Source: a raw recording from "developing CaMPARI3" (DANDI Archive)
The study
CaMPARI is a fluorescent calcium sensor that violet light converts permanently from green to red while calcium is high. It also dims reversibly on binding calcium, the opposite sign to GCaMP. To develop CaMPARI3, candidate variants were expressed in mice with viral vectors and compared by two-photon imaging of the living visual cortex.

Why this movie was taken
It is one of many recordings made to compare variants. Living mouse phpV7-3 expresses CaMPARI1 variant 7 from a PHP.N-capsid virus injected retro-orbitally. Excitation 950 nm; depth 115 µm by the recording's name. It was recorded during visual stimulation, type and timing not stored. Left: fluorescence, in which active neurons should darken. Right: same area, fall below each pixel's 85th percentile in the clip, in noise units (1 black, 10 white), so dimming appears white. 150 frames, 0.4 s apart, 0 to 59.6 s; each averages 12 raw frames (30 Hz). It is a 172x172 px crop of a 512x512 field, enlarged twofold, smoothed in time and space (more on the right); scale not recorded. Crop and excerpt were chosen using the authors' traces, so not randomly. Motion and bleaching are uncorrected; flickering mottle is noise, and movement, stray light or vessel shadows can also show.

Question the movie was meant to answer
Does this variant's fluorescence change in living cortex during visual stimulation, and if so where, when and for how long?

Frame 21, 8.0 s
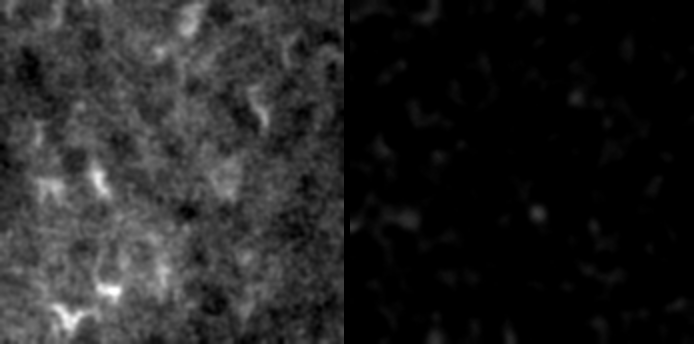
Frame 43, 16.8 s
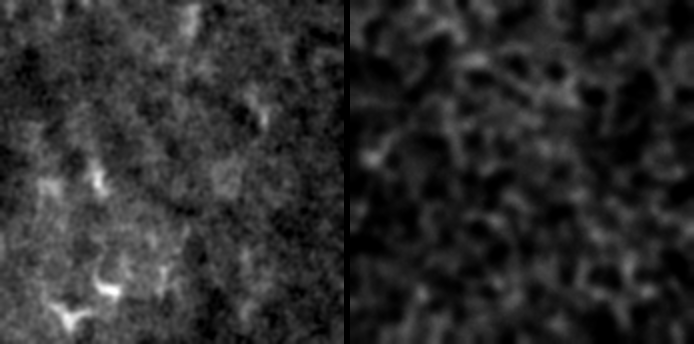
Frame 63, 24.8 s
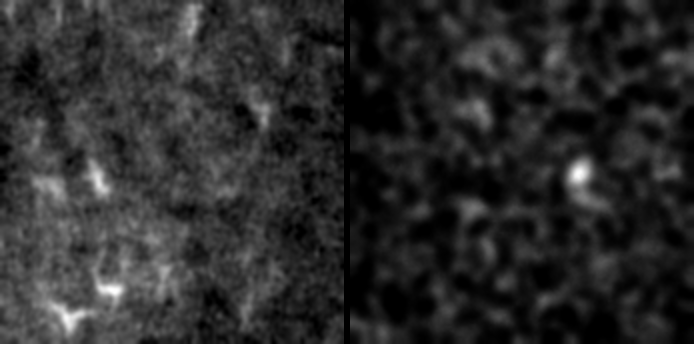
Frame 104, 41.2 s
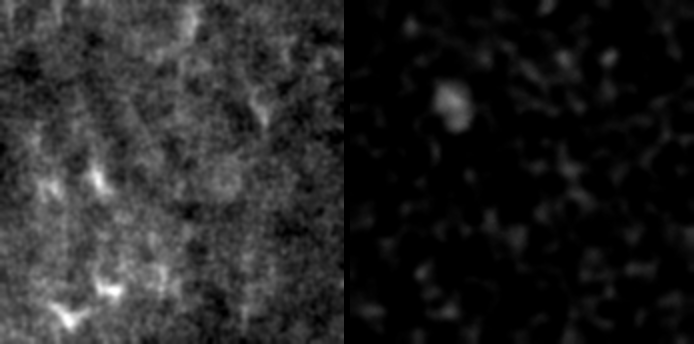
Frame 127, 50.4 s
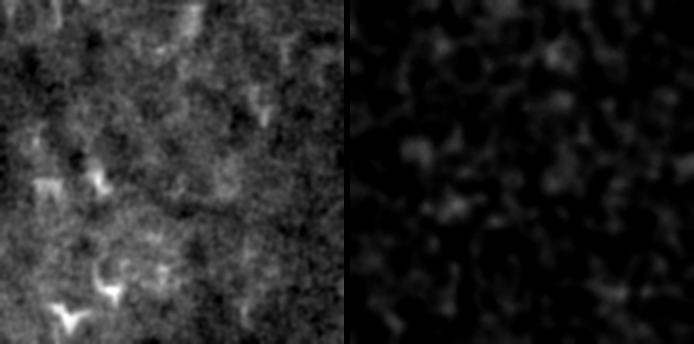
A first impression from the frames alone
Shared dimming of the tissue returns about every 8 s, with a fast fall and usually slower recovery. Seen: the fall panel goes from nearly empty (8.0, 15.2, 23.6 s) to mottled almost everywhere (10.0, 16.8, 24.8 s). The notes time onsets at 8.0, 15.6, 23.6, 31.6, 39.6 and 47.2 s, with losses of about 1.6 to 2.7%. Known: this sensor dims when calcium rises, and gratings drive neuropil in this layer. Inference: synchronous calcium entry into dendrites and axons in a trial rhythm would make a bulk neuropil response visible with a dimming sensor. A slow oscillation in blood volume, or focus drift, could give the same rhythm.

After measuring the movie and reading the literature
Cortex dims together every 8 s, one mouse
In two recordings from one mouse, the whole patch of imaged brain dims by 1 to 3% at the same moment of an 8-second cycle in 11 of 14 cycles, which fits a repeating visual stimulus, but whether the dimming is nerve-cell calcium or blood-flow shading is untested.

What could not be tested comes first: there is no stimulus log, no screen-off recording, no calcium-insensitive channel and no access to the full 9,640 frames. The dimming and its timing are measured; its cause is inferred.

The tissue does dim as a whole. The field mean falls 1.5-2.7% within 1.2 s in 6 of 7 expected cycles. All 64 tiles share the sign on average, and the response remains with bright structures masked. Locking is specific to 8 s (p=0.001). The seventh event is absent, and off-beat dips occur at 29.2 s and at 50.4 s, the reader's last frame. The clip was chosen around a cell's dip, but leaving that trial out keeps the lock (p=0.0025), and frame averaging suppresses aliased breathing or heartbeat to 5% or less.

The reader could not tell a stimulus rhythm from a slow oscillation. A second recording of the same mouse, deeper and from a much later excerpt, dims at the same phase counted from recording start (template r=0.89, p=0.0015), in 5 of 7 cycles. A free-running rhythm would not be expected to agree. A related CaMPARI study used 40 presentations of 4 s gratings with 4 or 8 s gray; with 4 s gray that makes 9,600 frames, close to this recording's length. I infer such a schedule. The claim stops at this mouse: 0 of 4 other mice show the lock clearly. V7-4 and V15-3 have 3 of 7 cycles each, V7-6 and V14-1 none.

What dims is open. Calcium in neuropil is plausible: gratings drive V1 neuropil strongly, the sensor darkens with calcium, and some cells in the companion recording dim far more than their surroundings. But GFP also dims at grating onset in V1, and after whisker stimulation within about 1 s in somatosensory cortex, so direction and speed decide nothing. Bright structures gave a mixed answer: 2 of 7 kept their contrast and 5 of 7 lost some. Image contrast follows the mean (r=0.6 and 0.8), which true dimming or a focus shift could both produce; lateral shift has no 8 s maximum. Screen light is disfavoured, since the change grows with brightness.

Conclusion: cycle-locked dimming is well supported in one mouse, a calcium part is somewhat more likely than not, and blood-volume shading is probably mixed in. The nearest paper, PMC9871923, describes cells dimming to gratings; only the field-wide description is new here. Folding all frames at 8 s, with a red control channel and screen-off runs, would decide it.

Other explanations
1. Visually evoked haemodynamic occlusion alone, about 33%. For: GFP in V1 falls at grating onset (PMC12119086); in S1 it reaches its minimum 1.05 s after whisker stimulation (PMC10853926). Against, weakly: a few structures depart from uniform loss, but occlusion can itself be patchy. Not separable here.
2. Spontaneous vasomotion or another free-running rhythm, about 6%. For: no log; the lock is clear in only one mouse; of all clock shifts, 2.5% (main) and 7.5% (891) do as well as the 4-5 s window by event count, and these include shifts adjoining the true one. Against: same clock phase in two recordings.
3. Focus or brain movement, about 6% as main cause. For: structure contrast follows the mean, r=0.6 in main and 0.8 in 891, with its maximum at 0.126 Hz in main, and image similarity r=0.68 in 891; real dimming could also do this. Against: all tiles share one sign; lateral shifts have no 8 s maximum. Axial motion was not testable.
4. Screen light reaching the detector, about 3%. Against: raw change grows with brightness (-3.0 to -5.5 in 887, -2.3 to -12.0 in 891) and the lock is not clear in other mice.
5. Bleaching, display scaling, averaging or clip selection, under 2%: falls recover, the raw-scale panel shows them, and a check covers selection and aliasing.

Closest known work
Nearest: PMC9871923, opened (16, 25, 30). Same: CaMPARI1 in mouse V1 at 950 nm dims to gratings, schedule compatible with 8 s. Differs: single cells only in the passages read; here the whole tissue.
PMC5519560, opened (20). Same: neuropil in V1 layer 2/3 responds to gratings more strongly and reliably than cells and is coherent to 200 um. Differs: indicators are OGB and GCaMP6s.
PMC12119086, opened (19, 26). Same: V1 layer 2/3 fluorescence falls at grating onset. Differs: calcium-insensitive GFP, so no calcium is needed.
PMC10853926, opened (21). Same: field GFP fall, minimum at 1.05 s. Differs: S1, whisker stimulus.
PMC6202339, opened (18, 31): CaMPARI2 in V1, 4 s grating plus 8 s blank, neuropil subtracted; koff values. PMC10570384, opened (17): 4 s grating plus 4 s gray with jGCaMP7s.
Left as new: only a description of field-wide, cycle-locked dimming with a CaMPARI1 variant, in one mouse.

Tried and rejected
Locking at periods other than 8 s: none in main. Fold correlations of main with other mice at true alignment were weak or negative (0.25, 0.30, -0.50) and 590 failed with missing values; redone with a kernel fold in a check. Split-half dip maps are unreliable (r=0.28 and 0.36), so no spatial pattern is claimed. Clip selection and aliasing as sources: rejected. Lateral motion and additive light: disfavoured. The binomial p for main in a check is circular, because main set the window, and is not used. Grating direction was not tested: order unknown, about one cycle of directions per clip.

